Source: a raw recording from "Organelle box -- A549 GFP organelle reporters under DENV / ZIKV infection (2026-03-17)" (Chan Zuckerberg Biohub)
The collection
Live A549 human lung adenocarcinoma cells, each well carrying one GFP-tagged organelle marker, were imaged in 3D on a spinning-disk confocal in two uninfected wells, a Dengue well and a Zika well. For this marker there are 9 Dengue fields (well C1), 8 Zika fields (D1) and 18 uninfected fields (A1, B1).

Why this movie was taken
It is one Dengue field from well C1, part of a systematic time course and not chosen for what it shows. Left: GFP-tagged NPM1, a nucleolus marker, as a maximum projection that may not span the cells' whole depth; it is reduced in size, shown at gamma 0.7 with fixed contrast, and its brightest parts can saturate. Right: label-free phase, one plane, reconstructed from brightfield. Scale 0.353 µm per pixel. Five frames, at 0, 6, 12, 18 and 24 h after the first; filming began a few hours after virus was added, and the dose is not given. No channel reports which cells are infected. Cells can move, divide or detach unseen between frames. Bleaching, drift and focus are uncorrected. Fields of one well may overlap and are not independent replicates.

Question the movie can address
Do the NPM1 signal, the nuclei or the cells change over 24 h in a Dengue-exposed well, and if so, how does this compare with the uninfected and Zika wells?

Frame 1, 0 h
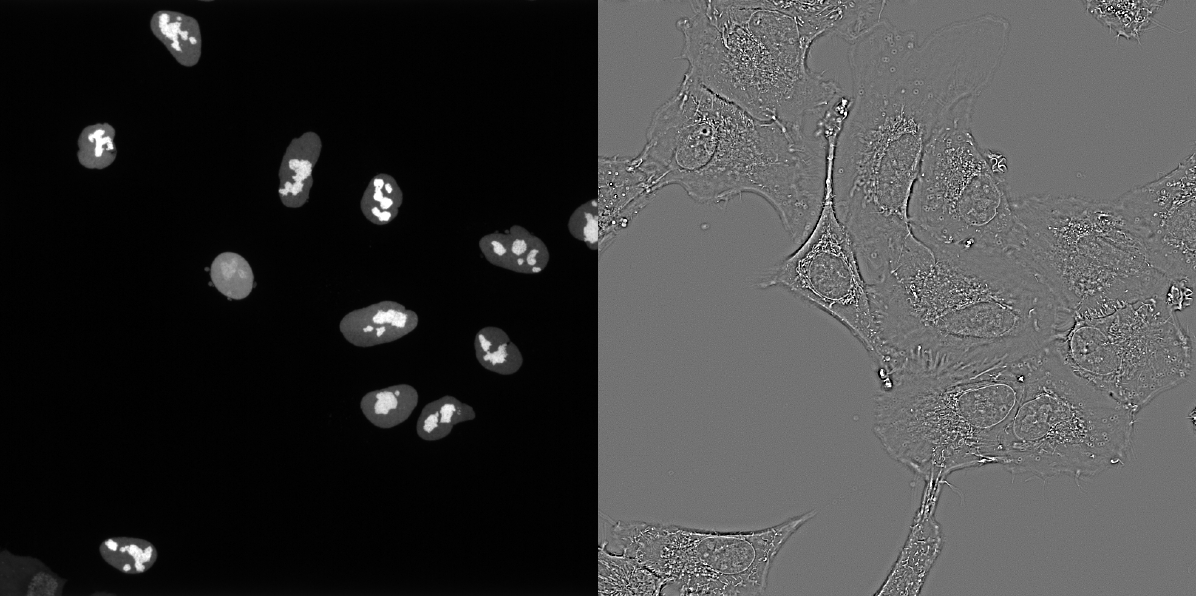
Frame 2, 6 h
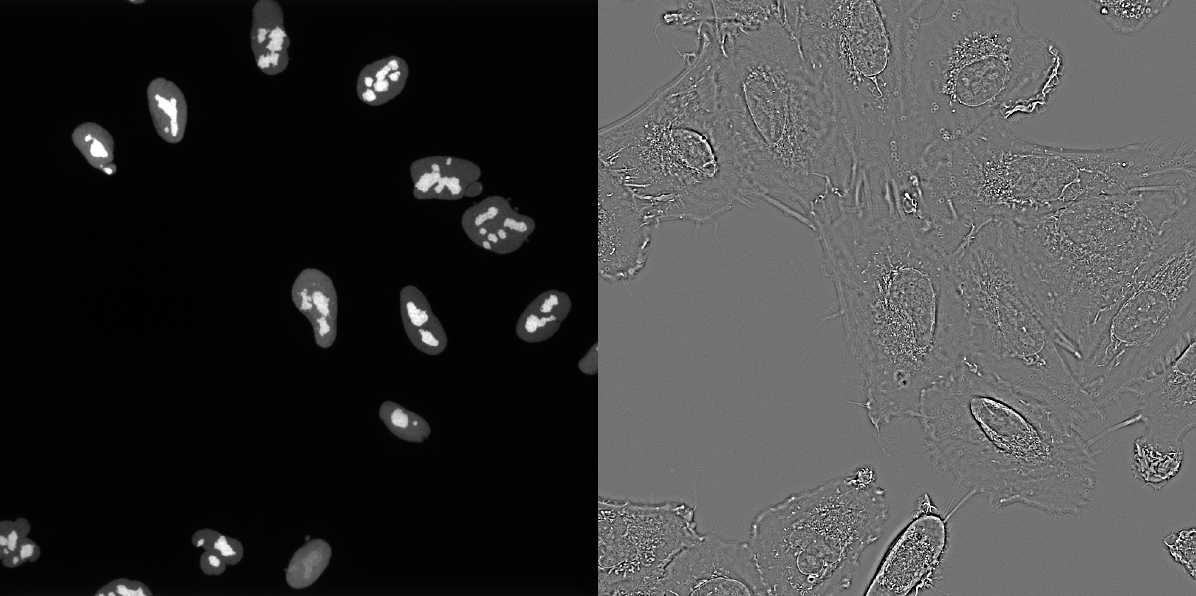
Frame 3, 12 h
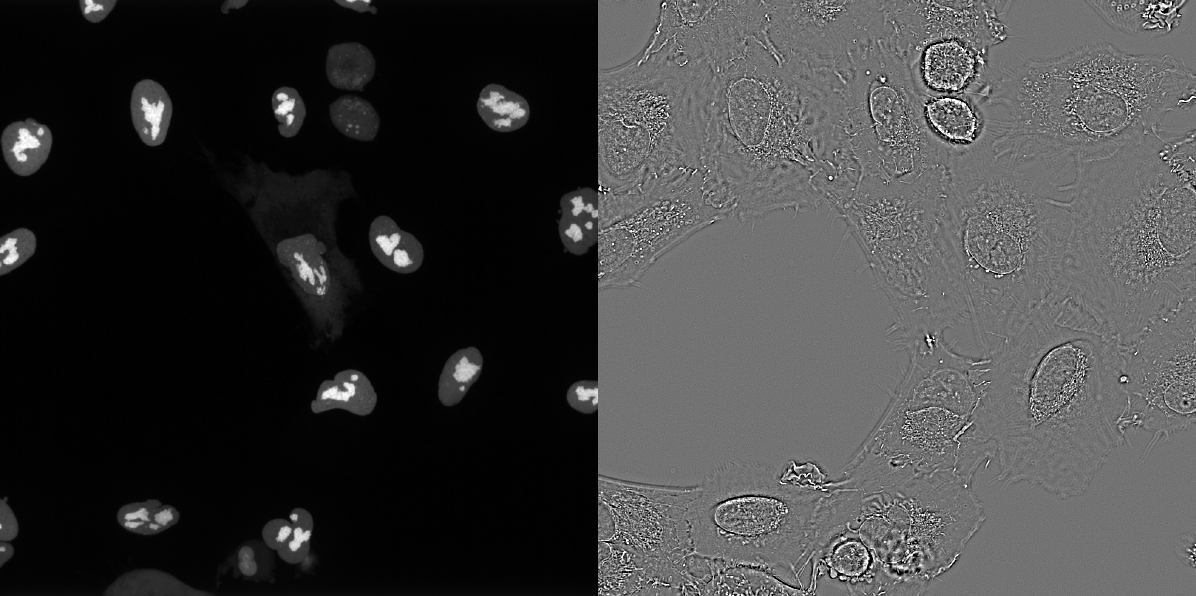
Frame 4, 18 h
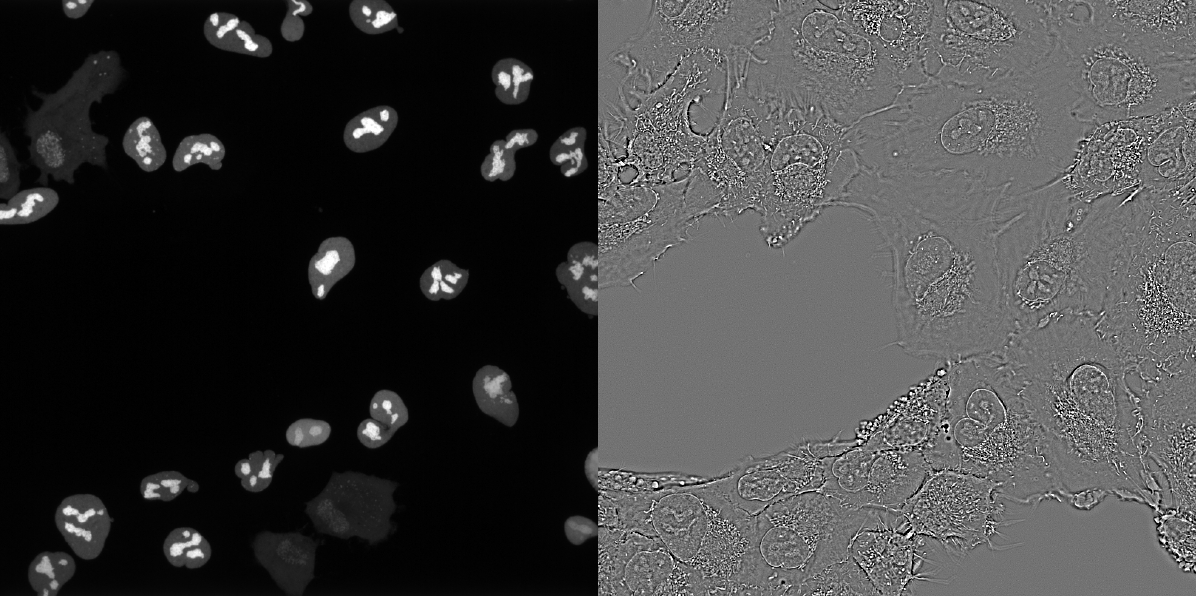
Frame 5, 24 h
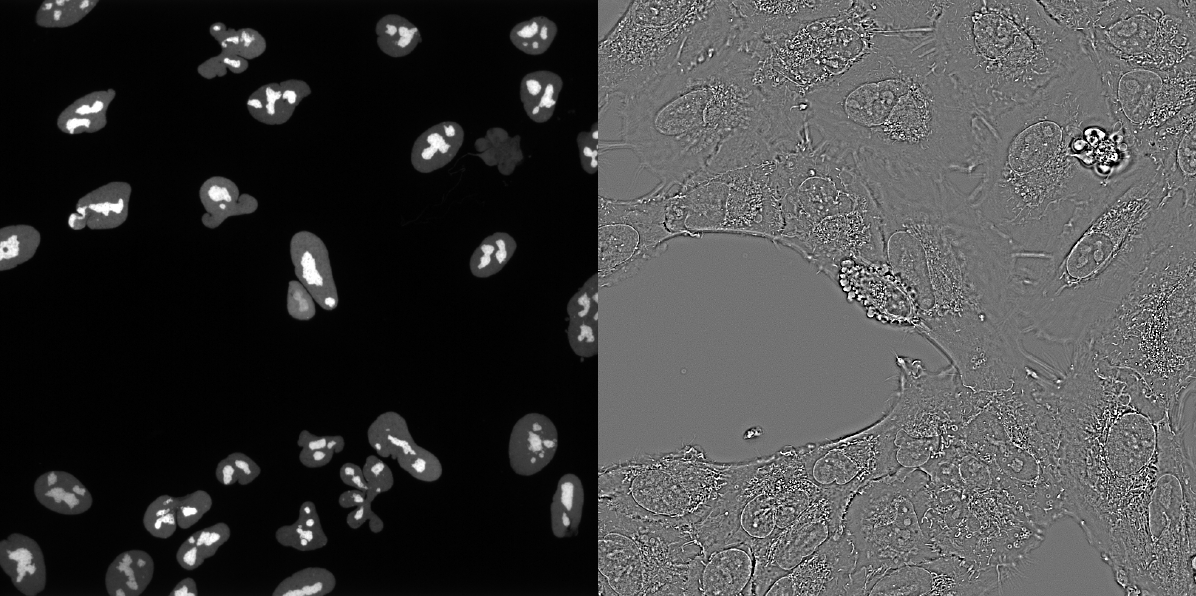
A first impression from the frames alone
A recent division may have produced multilobed nuclei, with nucleoli in several lobes. At 18 h two adjoining cells carry cytoplasmic NPM1 with grainy nuclei. At 24 h a cluster of small lobes, several holding their own nucleolus, sits almost where one of them was, with another lobed nucleus near the other's position. The notes treat early G1 and nuclear lobing separately; this suggests that lobing may arise at mitotic exit, when the nuclear envelope re-forms around poorly gathered chromosomes. Separate nucleoli would then reflect rDNA-bearing chromosomes distributed among the lobes. The link is inferred from position, and overlapping neighbouring nuclei could mimic one lobed nucleus.

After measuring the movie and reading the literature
Lobed nuclei where two newborn cells had been
Two newborn cells with compact-looking nuclei at 18 h may be the two cells with strongly lobed nuclei at nearly the same spot at 24 h, but their identity is unproven, and lobed nuclei in uninfected wells mean this is not evidence of a Dengue effect.

The test that matters most went against the proposed link: in three of three assignment runs the flower nucleus was not matched to the newborn cell beside it. Tracking, a DNA or lamin label, and a positive control for lobes in dim newborn nuclei are all missing. What follows is therefore one suggestive event.

At 18 h the lower sheet holds two touching, freshly spread cells with largely cytoplasmic NPM1-GFP and small grainy nuclei lacking mature nucleoli. From established knowledge, NPM1 disperses in mitosis and returns through small precursor bodies, so these are almost certainly newborn. At 24 h the same area holds a flower-shaped nucleus (272 µm², solidity 0.70) and a three-pointed one (156 µm², 0.85). The flower stays connected close to its nucleoplasm level, so it is probably one nucleus, though a maximum projection could merge neighbours. Four of five main lobes contain nucleolar bodies. The observation stands.

The lobed nuclei lie about 14 and 9 µm from the newborn ones. Cell layout in phase, and the better match of the older bilobed neighbour to another nucleus, favour identity; the assignment and a 3.5-fold area rise oppose it. I put identity at about 50%. The newborn nucleus looks like a bar at 18 h (solidity 0.87-0.92), which leans against lobes built at mitotic exit, but dim, blurred outlines could hide them. Mechanism is untested.

Across the six movies only three newborn pairs could be followed at all. In uninfected1_6 two bean-shaped newborn nuclei are replaced by lobed ones, but at matched threshold solidity falls clearly in one (0.87 to 0.68) and barely in the other (0.84 to 0.81). In DENV_0 a newborn pair probably became smooth or notched (0.92-0.97). The main pair is uncertain. Division does not regularly yield lobing.

Nothing here needs Dengue. At 24 h nuclei below solidity 0.9 number 6/21 and 9/29 in Dengue fields and 6/21, 3/18 and 9/21 in uninfected fields; touching nuclei inflate these counts. One uninfected2_1 nucleus is flower-like. The single Zika field is more lobed (14/22), but one field of one well cannot establish a viral effect.

The record has no paper. The nearest opened work reports nuclear blebs within about 12 h of mitosis in fibroblasts (PMC13761373); lobulated G1 nuclei follow faulty envelope reassembly after YB-1 loss (PMC4350100). What might be new is only multi-lobing with nucleoli in several lobes in A549, and that is unproven. Frames every few minutes with DNA and lamin labels would decide.

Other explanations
1. Wrong identity: the flower is the older bilobed nucleus at (382,418) or another interphase nucleus, about 40-45%. For: assignment in 3 of 3 runs denies D1-flower. Against: GFP level (74 against 56) and shape of the bilobed nucleus.
2. Cluster of crowded nuclei rather than one, about 7%. Against: bridges near nucleoplasm intensity, radial arrangement within one cell area. The projection could still produce it.
3. Within the identity-correct case, lobes made at envelope re-formation (first reader's mechanism): about 15-20% overall. For: known in perturbed cells (PMC4350100). Against: D1's bar shape at 18 h, which could hide fine lobes.
4. Dengue replication compartment or vimentin cage indenting the nucleus, about 15% as a contributor, compatible with either identity. For: asymmetric juxtanuclear compartments are reported in Zika- and West Nile-infected A549, and the one Zika field is the most lobed. Against: controls overlap the Dengue fields; no infection marker.
5. Apoptotic fragmentation, under 5%: the lobes keep bright nucleoli and the cell stays spread.

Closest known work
Nearest: PMC13761373 (opened): live NLS-GFP mouse fibroblasts; nuclear blebs typically form within 12 h after mitosis. Same: shape defects arise in the hours after division. Differs: blebs, not multi-lobed nuclei; no nucleoli, virus or A549. Left as new: only a possible multi-lobed example in A549 with nucleoli in several lobes, unproven here.
PMC4350100 (opened): YB-1 knockdown HeLa cells form lobulated nuclei at G1 from defective envelope reassembly and stray microtubules; thymidine arrest largely prevents it; cites paclitaxel and lamin knockdown. Same: the first reader's mechanism. Differs: perturbed cells.
PMC11647624 (opened): vimentin at nuclear concavities; TGFβ-induced dysmorphia in A549 needs vimentin. No mitotic link in the passages read.
PMC13288479 (opened): Zika and West Nile replication vesicles cluster on one side of the nucleus at the MTOC in A549, in a vimentin cage. No nuclear-lobe result in the passages read.
PMC10308086 (opened): nuclei are rounded just after mitosis and deform later.
PMC12968617 (abstract only): vimentin cage in Dengue and Zika infection.

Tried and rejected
Position and intensity assignment did not support D1-flower in any of 3 runs. Total-GFP matching was dropped: D2 is cut by the frame edge and a maximum projection does not conserve signal. The solidity screen detects the flower (0.70) but also flags touching nuclei. The D1/D2 outline used heavier blur (sigma 2) on a dim target and had no positive control, so 'unlobed at 18 h' is not established. In a check the row labelled 'unin2_1' read a folder (other8) I did not open, so its identity is unconfirmed and it is not used; correct uninfected2_1 values come from a check (folder other10). A large dim cell in ZIKV_8 frame 3 could not be linked to the flowers seen nearby at 18 h. Newborns in DENV_1 at 12 h, uninfected2_0 and uninfected2_1 could not be tied to single later nuclei. One search was refused at the limit.

